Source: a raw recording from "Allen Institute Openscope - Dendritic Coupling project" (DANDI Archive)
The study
Two depths of mouse visual cortex are imaged at once, one aimed at distal apical dendrites and one at cell bodies below, while awake head-fixed mice, free to run, watch familiar sequences and versions violating their patterns.

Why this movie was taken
It is one of many recordings, not chosen for what it shows, so it may be uneventful. Female mouse 698808 (Rbp4-Cre;Camk2a-tTA;Ai93, 114 days), lateromedial visual area. Two-photon GCaMP6f in layer 5 pyramidal neurons; brightening reports calcium rises. Left: nominal 20 µm, aimed at apical dendrites. Right: nominal 327 µm, aimed at cell bodies. Bright cells can ghost at the same spot in the other panel (crosstalk). Clip 0 to 50.12 s, 160 frames, about 0.3 s each (3 raw frames averaged, 9.5 Hz). Motion-corrected and denoised by the authors; fixed contrast set separately per panel, gamma 0.7; scale not recorded; may be rotated or mirrored. Movies, with 1 s blanks between: 'worms' forward 0.8-9.8 s; 'Touch of Evil' forward then reversed 10.8-19.8 s; 'flower' forward 20.8-29.8 s, forward then reversed 30.8-39.8 s, reversed 40.8-49.8 s. Mean running (2.5 s bins) was 2, 9, 2 cm/s over 2.5-10 s and 17, 6 cm/s over 17.5-22.5 s, otherwise about 0.

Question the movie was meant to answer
Does coupling between apical dendrites and somata depend on how well visual input matches predictions?

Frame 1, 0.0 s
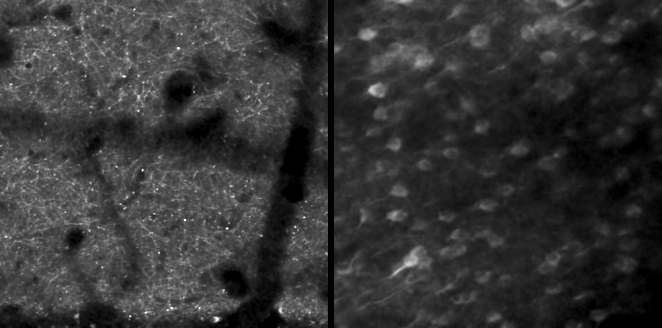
Layer 5 pyramidal neurons span the cortex. Their somata sit deep and integrate largely feedforward and local input, while each sends an apical dendrite to a tuft near the pia, where, in other work, feedback axons from higher areas and thalamus converge. Spikes travelling back up the trunk can combine with tuft input to trigger dendritic calcium spikes, which promote somatic bursting; this is the coupling the experiment tests, asking whether it shifts when familiar movies break their expected order.

In the superficial plane, GCaMP6f fills a dense felt of fine processes and bright puncta, probably tuft branches and spines with some labelled axons. Unlabelled blood vessels cut through it as dark bands and round profiles. In the deep plane, somata are scattered, many with dim centres because the indicator is largely excluded from the nucleus. One of the brightest, in a tight cluster, has a thick tapering process, probably its apical trunk leaving obliquely.

The mouse is in the brief blank before 'worms'. Most somata are dim to moderate, consistent with low or sparse firing, but a single frame cannot separate raised calcium from strong expression. Nor can it match any tuft branch to its own soma.

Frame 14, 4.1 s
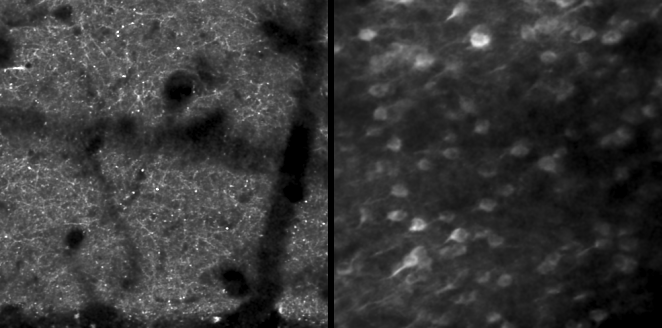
Layer 5 somata are firing sparsely, then several become active together about 3 s into 'worms'. The isolated bright soma seen in the blank had faded by 0.6 s and stayed dim, so much of its brightness was a calcium transient, not strong expression. An upper-edge cell rose from 0.3 s and peaked at 0.6 s, before the movie began, so visual onset did not drive it. Little else fired until 3.2 s, when the clustered neuron and its thick process brightened together, then largely faded by 4.1 s, as expected if GCaMP6f calcium from a brief burst is cleared quickly. Spikes probably spread into this proximal dendrite. By 4.1 s a different set is bright: a large round soma, two near the cluster and one with a tapering process. These processes lean the same way, supporting oblique apical trunks.

In the superficial plane, a short dendrite-like segment at the field edge, a smaller spot on a second branch below it and a few aligned puncta light up in the same frame as the round soma, while most of the felt stays steady. The segment has no bright soma at its matching position, arguing against crosstalk. The round soma is a candidate parent, but several somata rise at once. Movie content and slow running overlap here, so neither can be credited.

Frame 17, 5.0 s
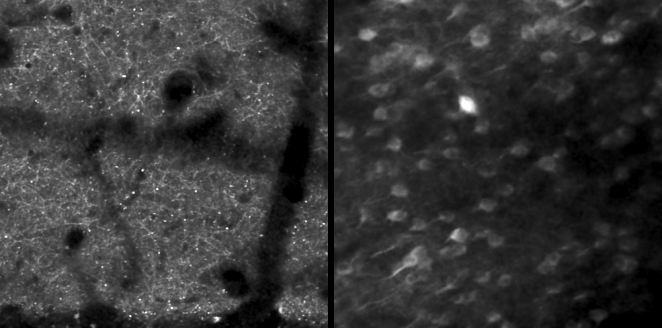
Layer 5 activity passes from cell to cell, with each neuron firing its own brief bout rather than the population rising together. The large round soma stays active to 4.4 s and fades by 4.7 s. The neuron with the tapering process peaks at 4.4 s, its proximal process brightening with it, then declines over about 0.6 s. A previously dim, angular soma begins rising at 4.4 s and is the brightest cell by 5.0 s. GCaMP6f normally peaks within about 0.1 s of a single spike, so this climb over successive frames suggests continued spiking, probably a burst train.

Near the pia, the short segment and aligned puncta fade by 4.7 s, showing that their signal was also a transient. No clear new tuft signal accompanies the angular cell's rise. That does not show uncoupling: its oblique trunk may put its tuft outside this field, or its few thin branches may be lost in the felt.

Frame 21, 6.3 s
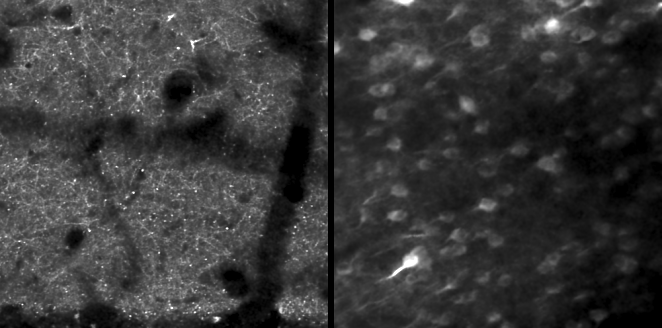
Layer 5 activity keeps moving between neurons while one or more dendrites near the pia become active. The angular soma fades from 5.0 s but is still raised at 6.3 s, suggesting a large calcium load or continued, declining firing. Another soma peaks at 5.7 s. By then a neuron near the upper edge has lit up abruptly together with a thick process beside it, fitting bursts; the process fades faster than the soma, as expected if a thinner compartment clears calcium sooner. The clustered neuron rises more gradually through 6.3 s, its second bout.

Near the pia, a forked segment and a short neighbour appear at 6.3 s. Activity on both sides of the fork implies a signal beyond one spine, either a local dendritic event or arriving spikes. No matching bright soma suggests crosstalk, but the parent cell is unknown. Average running is faster in this period, a possible contributor.

The newly lit process is uncertain in origin. It is thickest and brightest at the field edge and tapers toward the lit soma, so it may belong to a second cell at the edge, with a trunk leaning the same way as the clustered neuron's, rather than leaving this soma in the opposite direction.

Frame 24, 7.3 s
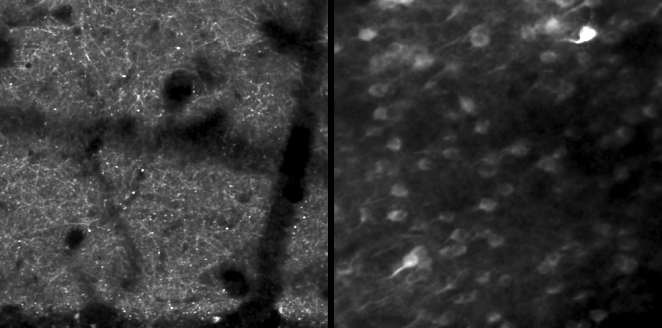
Layer 5 activity moves to another neuron while the earlier bouts end. A soma beside the fading upper-edge cell is only modestly raised at 6.6 s, then becomes intensely bright by 6.9 s along with its thin, curved process. Both remain bright at 7.3 s. This steep, sustained rise suggests a burst or rapid spike train, with calcium entering the soma and proximal neurite together, though the display is saturated and hides any later growth. The clustered neuron's second bout declines in soma and process from 6.3 s, and a soma above it makes a smaller rise, peaking at 6.6 s.

Near the pia, the forked dendrite and its neighbour have lost most of their signal by 6.6 s, so theirs was a brief event, probably cleared quickly from thin branches. Different segments light up at 6.9 s and largely fade by 7.3 s. Their onset coincides with the new somatic bout, but one coincidence cannot show a shared cell or coupling.

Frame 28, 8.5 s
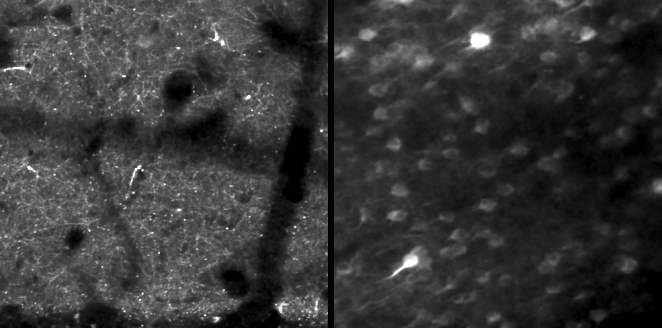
Layer 5 firing shifts again, and this time several dendrites near the pia become active together. The clustered neuron begins a third bout: its soma and thick process dim at 7.6 s, brighten together by 7.9 s and remain raised at 8.5 s, fitting a renewed burst. The neuron beside the upper-edge cell declines over about a second, its curved process fading first. The round soma is quiet through 8.2 s, then saturates by 8.5 s, probably a strong burst; cells at two edges of the field also brighten.

Near the pia, one branched segment flickers on at 7.6 s and fades. By 8.5 s a different branch near it is active, along with several widely separated segments. Their elongated shapes and positions do not match the round soma, so its crosstalk cannot explain them. Two of them, the field-edge segment and the branch below it, are the ones that lit with this same soma at 4.1 s, so a second joint event makes them candidate parts of its tuft. The remaining segments were silent at 4.1 s and could belong to the other active cells, or to the same tuft recruited more fully by a stronger burst.

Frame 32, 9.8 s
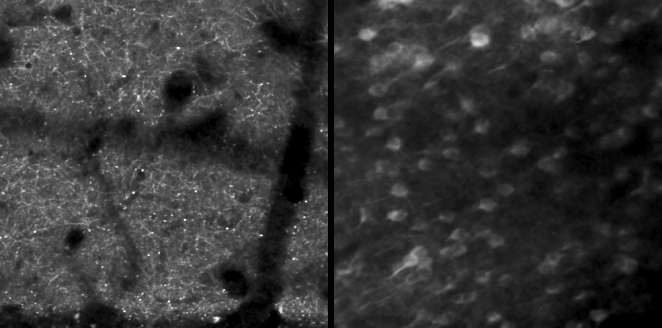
Layer 5 neurons are now mostly clearing calcium as 'worms' ends, with little new firing. The dendrites near the pia that became active together also fade together, already weaker at 8.8 s and back in the felt by 9.1 s. This shared offset adds modest support for a common event, but one tuft and several co-driven cells would look alike.

The round soma stays saturated through 8.8 s, then declines until its dim nucleus shows again, though it is still raised at 9.8 s. Its slower decay fits a larger volume clearing calcium, or a few later spikes, so outlasting the dendrites does not rule it out as their parent. For the field-edge segment and the branch below it, it is the better candidate, because it was also active with them at 4.1 s when the two side-edge cells were silent. For the other segments those side-edge cells, fading on nearly the same schedule, are equally plausible partners. The clustered neuron's third bout decays in both soma and process.

One upper-edge cell brightens at 9.1 s, then partly fades, without obvious new tuft activity, so somatic and visible tuft signals do not always pair.

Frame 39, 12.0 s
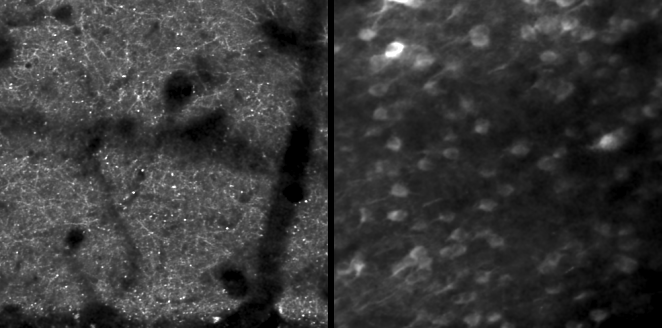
Layer 5 neurons stay mostly quiet through the blank, then fire one after another once 'Touch of Evil' starts. The round soma and the clustered neuron keep clearing calcium, the latter's thick process sinking almost into the background by 12.0 s. A cell at the upper edge is already bright at 10.7 s, about when the movie starts, so it may not be driven by it. A soma in the upper group lights up between 10.7 and 11.3 s, then decays, while a thin neurite, probably a dendrite, brightens and fades with no obvious bright soma attached; its parent probably lies out of plane. A lower side-edge cell follows at 11.7 s, and a soma on the opposite side rises from 11.7 to 12.0 s. Another soma saturates within one frame at 12.0 s, probably a burst, as an upper-edge cell and its process brighten.

The mouse is now nearly still, so running is not needed for such bouts. Near the pia, no clear branch event matches them, again showing that somatic activity often lacks a visible tuft partner here.

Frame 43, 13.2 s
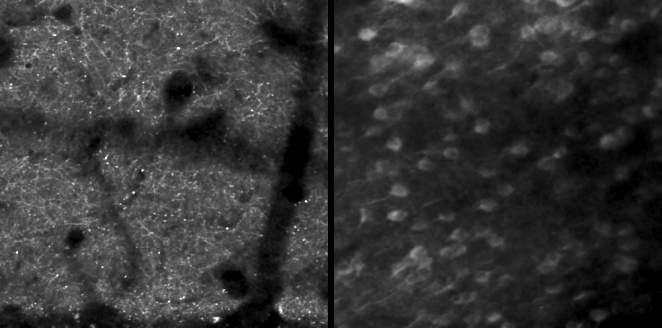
Layer 5 is settling back toward quiet: most of the neurons that fired early in 'Touch of Evil' are clearing calcium, and few new ones replace them. The soma in the upper group stays saturated through 12.3 s, then drops steeply by 12.6 s. By 13.2 s it is close to its neighbours' brightness, its dim nucleus visible again. That decay fits a short burst followed by rapid calcium extrusion and buffering rather than sustained firing, although saturation hides when the fall began. The soma on the opposite side fades more gradually, while the lower side-edge cell and the upper-edge cell with its process also decline.

The main new deep signal is a modest rise by 12.9 s in a small cell or process near the upper edge, probably a weaker response than the preceding burst.

Near the pia, a few puncta beside a vessel brighten by 12.6 s and persist, without obvious spread along a branch. They could be spines or boutons and give no evidence of a tuft-wide event accompanying the somatic bursts.

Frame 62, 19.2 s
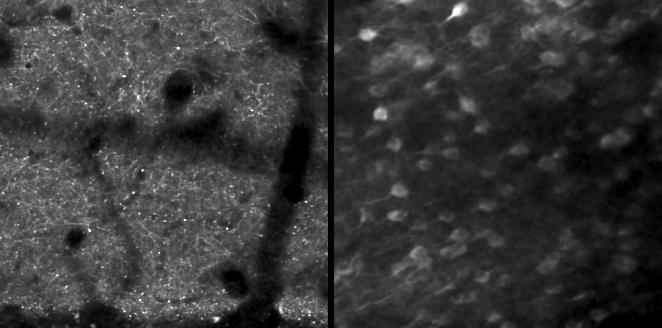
Layer 5 is quiet for only about a second before an upper-edge neuron bursts at 14.5 s, its process brightening with it, while near the pia a forked dendrite across a vessel and several separate segments light up in the same frame and are gone by 15.1 s. The shared onset makes this neuron a candidate parent.

If 'Touch of Evil' reverses halfway, near 15.3 s, two small somata and another set of branches, including one forming a sharp bend, become active together at 15.8 s, just after the switch. One such event cannot establish a violation response, since a larger dendritic event came before the switch, and no population-wide surge follows. A mid-field soma then peaks at 17.0 s, an upper-group one at 17.3 s and a side-edge cell near the upper corner at 18.0 s, with dendrite segments, one beside a vessel, brightest at 18.3 s.

The upper-edge neuron bursts again at 18.6-19.2 s, just as strongly, but the fork stays dark. Either another cell owns the fork, or the same neuron's spikes failed to reach it this time; in V1, about 40% of layer 5 somatic events fade before the tuft [PMC6974354]. The mouse runs fast from about 17.5 s, so arousal or locomotion could contribute to the later activity, but not to the events at 14.5 and 15.8 s.

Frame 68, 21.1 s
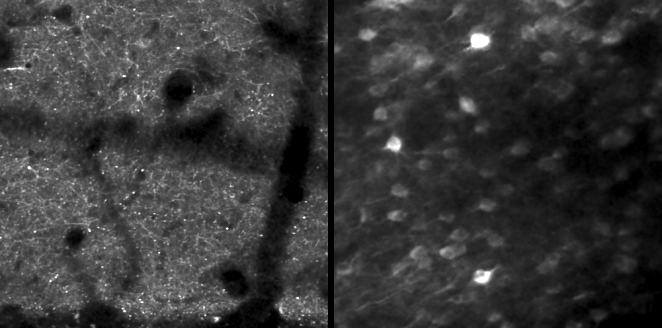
Layer 5 passes activity from a single neuron to a small group as the blank ends and 'flower' begins. The spindle-shaped soma, the angular cell that fired at 5.0 s, is strongly active by 19.5 s, before 'Touch of Evil' ends, and peaks around 19.9 s with a hazy process leading from it, probably its apical trunk passing out of focus. The process fades first; the soma takes over a second, consistent with a burst followed by calcium clearance. Separate dendrite segments near the pia, two beside or across vessels, follow the same rise and peak but fade sooner. They are weak candidates for its tuft, because its 5.0 s bout showed no such partner.

At 20.8 s the round soma and a smaller one brighten together and keep climbing, suggesting continued spiking; a lower soma joins abruptly by 21.1 s. The field-edge segment and the branch below it light up at 20.8 s, without matching somata to suggest crosstalk. They have now accompanied all three bouts of the round soma and appeared at no other time, which makes them probable parts of its tuft, although input shared by separate cells would look the same. Shared onset near movie start fits a visual response, but 0.3 s sampling cannot exclude earlier onset, and the mouse is still running, though more slowly on average.

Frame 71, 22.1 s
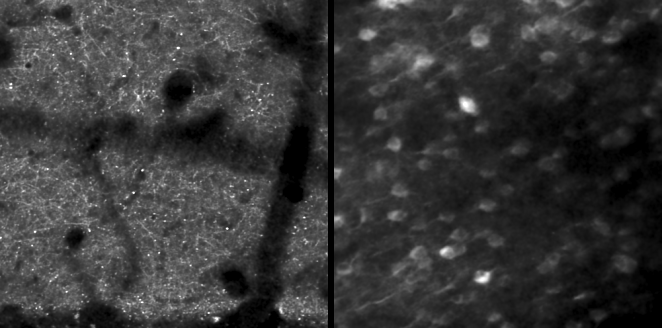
Layer 5 reaches its broadest activity so far at 21.4 s, about half a second into 'flower', then hands the activity on rather than sustaining it. At that moment the round soma is already falling while the lower soma, a soma beside it, an upper-edge cell and one near the upper group are all bright, fitting bursts spread over a few hundred milliseconds. The round soma and its smaller partner show dim nuclei again by 21.8 s, as expected if calcium is cleared after a short burst. The lower soma and the one beside it, lit by 21.4 s, are declining by 22.1 s. In the upper group, a short neurite brightens at 21.4 s and fades within about 0.6 s, while the hazy soma-like body in line with it stays raised, again fitting faster clearance in a thin process. The spindle-shaped soma, still raised at 21.1 s, then climbs through 21.8 s to 22.1 s, probably a renewed bout. Movie onset and residual running coincide here, so neither can be credited alone.

Near the pia, the field-edge segment is gone by 21.4 s, when a brief signal appears beside the large vessel and fades. The spindle cell's renewed rise has no clear superficial counterpart, weakening its earlier pairing with the dendrites there.

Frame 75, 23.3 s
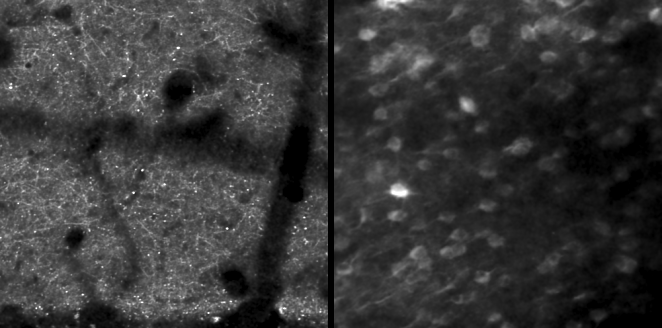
Layer 5 moves from clearing its early 'flower' activity to a fresh set of neurons, with little sign of sustained population firing. The two lower somata drop sharply by 22.4 s. The spindle-shaped soma declines over more than a second, suggesting a larger calcium load or a few continuing spikes.

In the upper group, two thin neurites and the hazy bodies beside them brighten to a peak at 22.7 s, one starting by 22.4 s, then fade by 23.3 s. They may be neighbouring cells driven together, though overlapping out-of-focus tissue prevents firm assignment. A mid-field soma and its process rise from 23.0 s. By 23.3 s a previously dim soma saturates within one frame, with short processes lit at opposite ends, probably a burst carrying calcium into proximal neurites; an upper-corner cell brightens with it.

Near the pia, no clear branch event accompanies these changes, which again leaves coupling unresolved. Running has largely stopped after 22.5 s, so the new bouts do not require ongoing locomotion.

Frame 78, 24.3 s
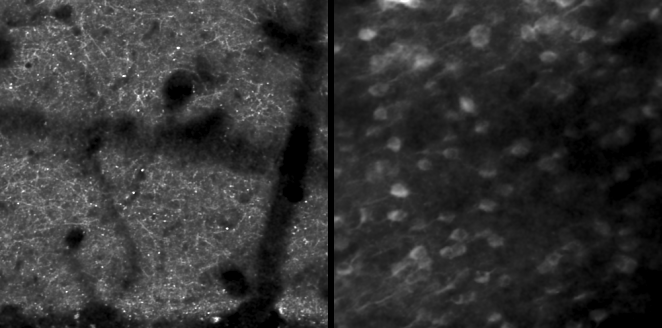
Layer 5 returns to clearance, with no fresh group of neurons taking over. The soma that saturated at 23.3 s stays saturated and spreads slightly across its profile at 23.6 s, so its spiking probably ran on for a few hundred milliseconds. It then falls steeply through 24.0 s to 24.3 s, while its short processes have nearly vanished by 24.0 s. The mid-field neuron follows the same order: its process has largely faded by 23.6 s and its soma is near baseline by 24.0 s, consistent with a smaller burst. The upper-corner cell also dims. The spindle-shaped soma declines only gradually and is still raised, again favouring a larger calcium load or a few continuing spikes.

Near the pia, the felt stays steady and no branch clearly lights up, even during the saturated cell's peak. This strong somatic event therefore has no visible tuft partner here, but its tuft may lie outside the field.

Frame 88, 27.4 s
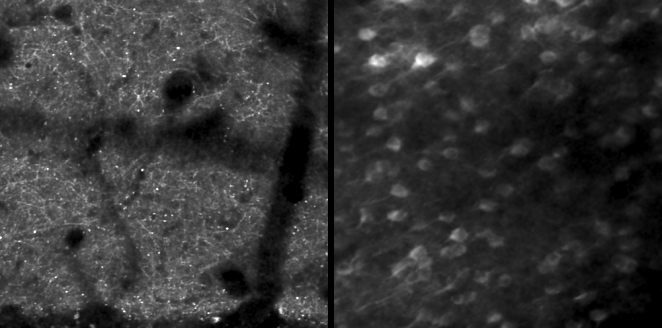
Layer 5 first clears its leftover calcium, then a few neurons fire separate bouts before two become active together. The spindle-shaped soma keeps fading through 26.8 s, with no sign of another bout. A side-edge cell is bright by 25.5 s and holds a plateau to about 26.2 s, suggesting continued spiking, while a soma in the lower cluster climbs later to a peak at 26.2 s; both are falling at 26.5 s and the clustered soma has faded by 27.4 s. A soma on the opposite side is bright at 26.5 s and already declining at 26.8 s. Two upper-group somata, both at baseline at 27.1 s, then light up strongly by 27.4 s, fitting near-simultaneous bursts from shared input, local connections or chance.

Near the pia, one elongated dendrite segment is bright at 26.5 s and gone by 26.8 s, with no bright soma at its matching position to suggest crosstalk. It overlaps the opposite-side soma's bout, but the pairing is unproven. The later paired somatic activity has no clear branch counterpart. With 'flower' running forward and the mouse nearly still, neither reversal nor locomotion is required.

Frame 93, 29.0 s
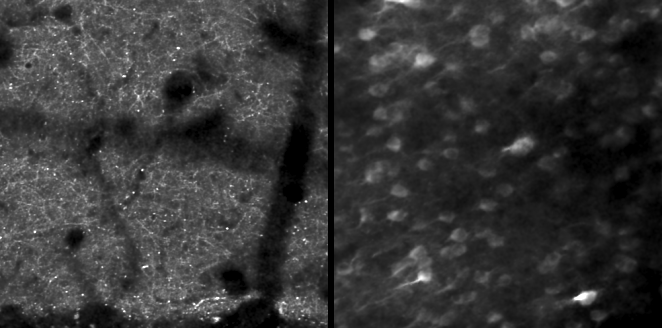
Layer 5 finishes its paired upper-group bout, then recruits a fresh, widely spaced set of neurons while dendrites near the pia become active. The two upper somata rise and peak together at 27.7 s, one with a short bright process, and then separate: the first is fading by 28.0 s while its partner stays saturated, suggesting continued spiking. The partner then decays over about a second, its process fading first.

At 28.7 s a mid-field soma with a short process and a lower-corner cell begin rising, and both climb further by 29.0 s. A lower-cluster soma and its tapering process then light up together, as does an upper-edge cell, fitting bursts. This soma sits beside the clustered neuron that fired during 'worms' and is probably a neighbour with a similarly directed process.

Near the pia, a long dendrite-like segment at the lower margin and shorter, separate segments are clearly active by 29.0 s. Corner-cell crosstalk might add to one end of the long segment, but not to its full length or the others. Shared onset permits coupling, but with several somata rising at once, common drive is equally plausible.

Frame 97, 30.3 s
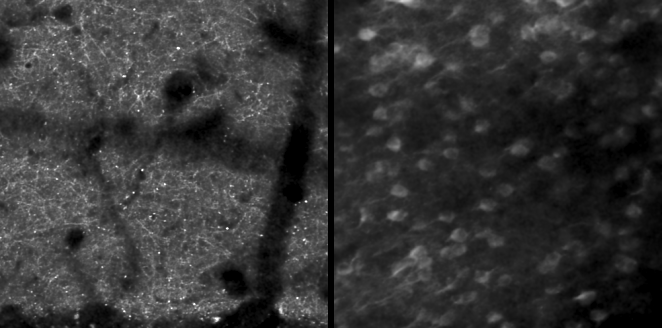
Layer 5 is clearing calcium as 'flower' ends, with each neuron recovering on its own schedule. The lower-cluster soma and its tapering process lose most of their signal by 29.3 s, and the mid-field soma falls steeply by then and more slowly afterwards, both fitting brief bursts. The lower-corner cell stays very bright through 29.3 s and is still slightly raised at 30.3 s, suggesting a larger calcium load or a few later spikes.

Near the pia, the short and long segments have about halved by 29.3 s and sunk into the felt by 29.6 s. This timing is closest to the lower-cluster and mid-field neurons, but thin branches can clear calcium before their own soma, so the corner cell remains a possible parent.

Around the start of the blank, a curved neurite at the side edge brightens by 29.9 s and persists, with a nearby soma modestly raised by 30.3 s. Whether they belong to one cell is unclear, and this could be an offset response or spontaneous firing. No clear new tuft event accompanies it.

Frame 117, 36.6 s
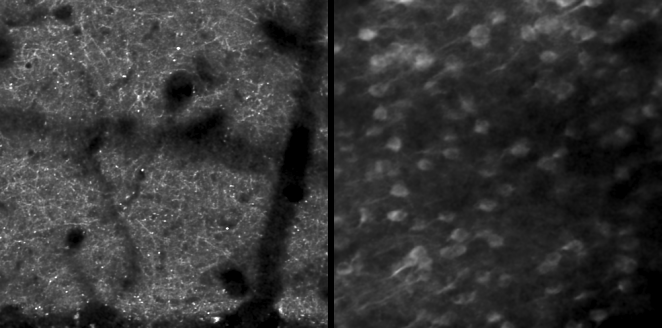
Layer 5 stays sparse as 'flower' starts again, with isolated bouts rather than the multi-cell onset of its first showing. The side-edge curved neurite and the soma near it have both dimmed by 31.2 s; fading together fits one cell but does not prove it. The lower soma that fired at 21.1 s brightens with a short process from 31.2 s, peaks at 31.5 s and is near baseline by 32.5 s, probably a short burst. A hazy cell and thin neurite are modestly raised at 31.2 and 32.5 s, and an upper-edge cell peaks at 33.1 s.

The thick upper-edge process seen at 5.7 s rises from 34.4 s and steps up again at 35.6 s, fading by 36.6 s. If the reversal comes halfway, near 35.3 s, it began before the switch. The soma at its tapering end stays at baseline throughout, so the process probably belongs to another cell at the field edge, although an event confined to the dendrite would look similar. An upper-group soma then fires at 35.9 s and a small lower-side soma at 36.2 s. Such short sequences also occurred during forward play, so a violation response is not established.

Near the pia, no branch lights up at any time in this interval.

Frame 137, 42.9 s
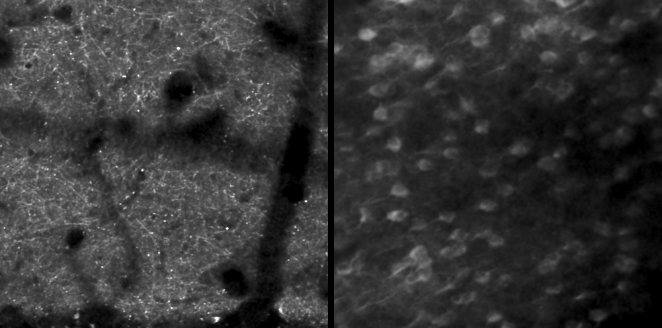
Layer 5 produces one strong single-cell burst in the later part of 'flower', then returns to isolated bouts with little response to the fully reversed movie. The clustered neuron and its process, both only slightly raised at 36.6 s, brighten together by 36.9 s, peak at 37.2 s and lose most of their signal by 38.8 s, fitting a brief burst. Soma and process rise in the same frames, so 0.3 s sampling gives no sign that the dendrite led. An upper-edge cell brightens modestly alongside, and a hazy mid-field soma and a side-edge soma are briefly raised at 37.5 s, when the burst is already declining, so shared drive is possible but the partners are weak.

A soma on the opposite side is bright at 40.7 s, just before reversed 'flower' begins, and an upper-edge cell lights up at 41.9 s and fades over about a second. Near the pia, no distinct branch event occurs at any time here, even at the clustered neuron's peak, when only a faint ghost of the soma and its process appears at the matching spot. Spikes in this neuron may have died out along the trunk, or its tuft may lie elsewhere. It also fired during forward movies, so its burst is no evidence of a violation response.

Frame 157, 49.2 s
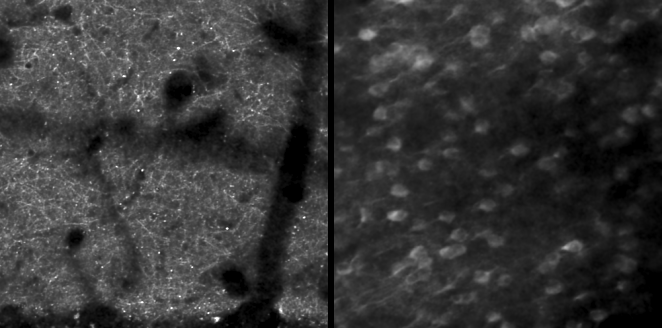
Layer 5 stays sparse through most of reversed 'flower', with brief bouts passing between separate neurons and no sustained population response. The spindle-shaped soma fires again at 45.1 s, more weakly than at 5.0 or 19.9 s, loses most of its signal by 46.0 s and then declines slowly. An upper-group soma, one of the pair active at 27.4 s, bursts at 45.4-45.7 s and is falling by 46.0 s; its former partner stays silent, which argues against a strong fixed link between them. A round side-edge soma is raised at 45.7-46.0 s and fades by 47.0 s. A lower soma, already among the brighter resting cells, brightens further at 48.2 s and is nearly back by 48.5 s, when a soma near the lower cluster rises. A different lower soma with a tapered end peaks at 48.9 s and is declining by 49.2 s.

Near the pia, no dendrite-like branch becomes active. Only a faint oblique row of beads brightens slightly at 44.4-45.1 s, more like an axon than a dendrite, starting before the spindle cell. Reversed playback alone therefore evokes no obvious broad tuft or somatic surge here, although one presentation cannot test coupling.

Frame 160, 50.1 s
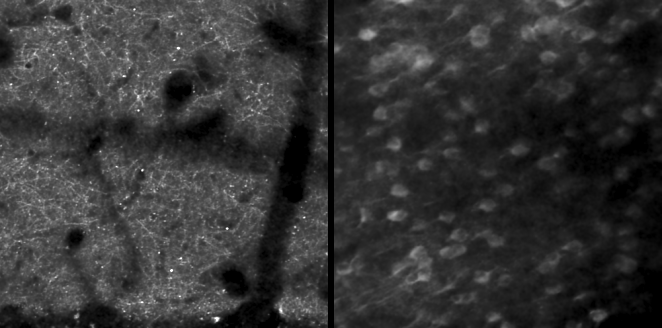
Layer 5 keeps handing brief activity between single neurons and pairs as reversed 'flower' ends and the blank begins, with no population-wide offset response. The lower soma with the tapered end loses most of its signal by 49.5 s, fitting a few spikes or a short burst followed by fast clearance. Two other lower somata, one already moderately raised, peak together at 49.5 s and are falling by 49.8 s. A soma in the lower cluster then brightens at 49.8 s and is partly cleared by 50.1 s. Its rise coincides with movie offset, but similar bouts occurred throughout, so spontaneous firing is equally likely.

Near the pia, an isolated punctum is bright by 49.8 s and persists, perhaps a spine or bouton, but no branch-wide event accompanies these somatic bouts. The clip thus ends with somatic and visible tuft activity only occasionally coincident; unknown parentage and single presentations leave prediction-dependent coupling untested.

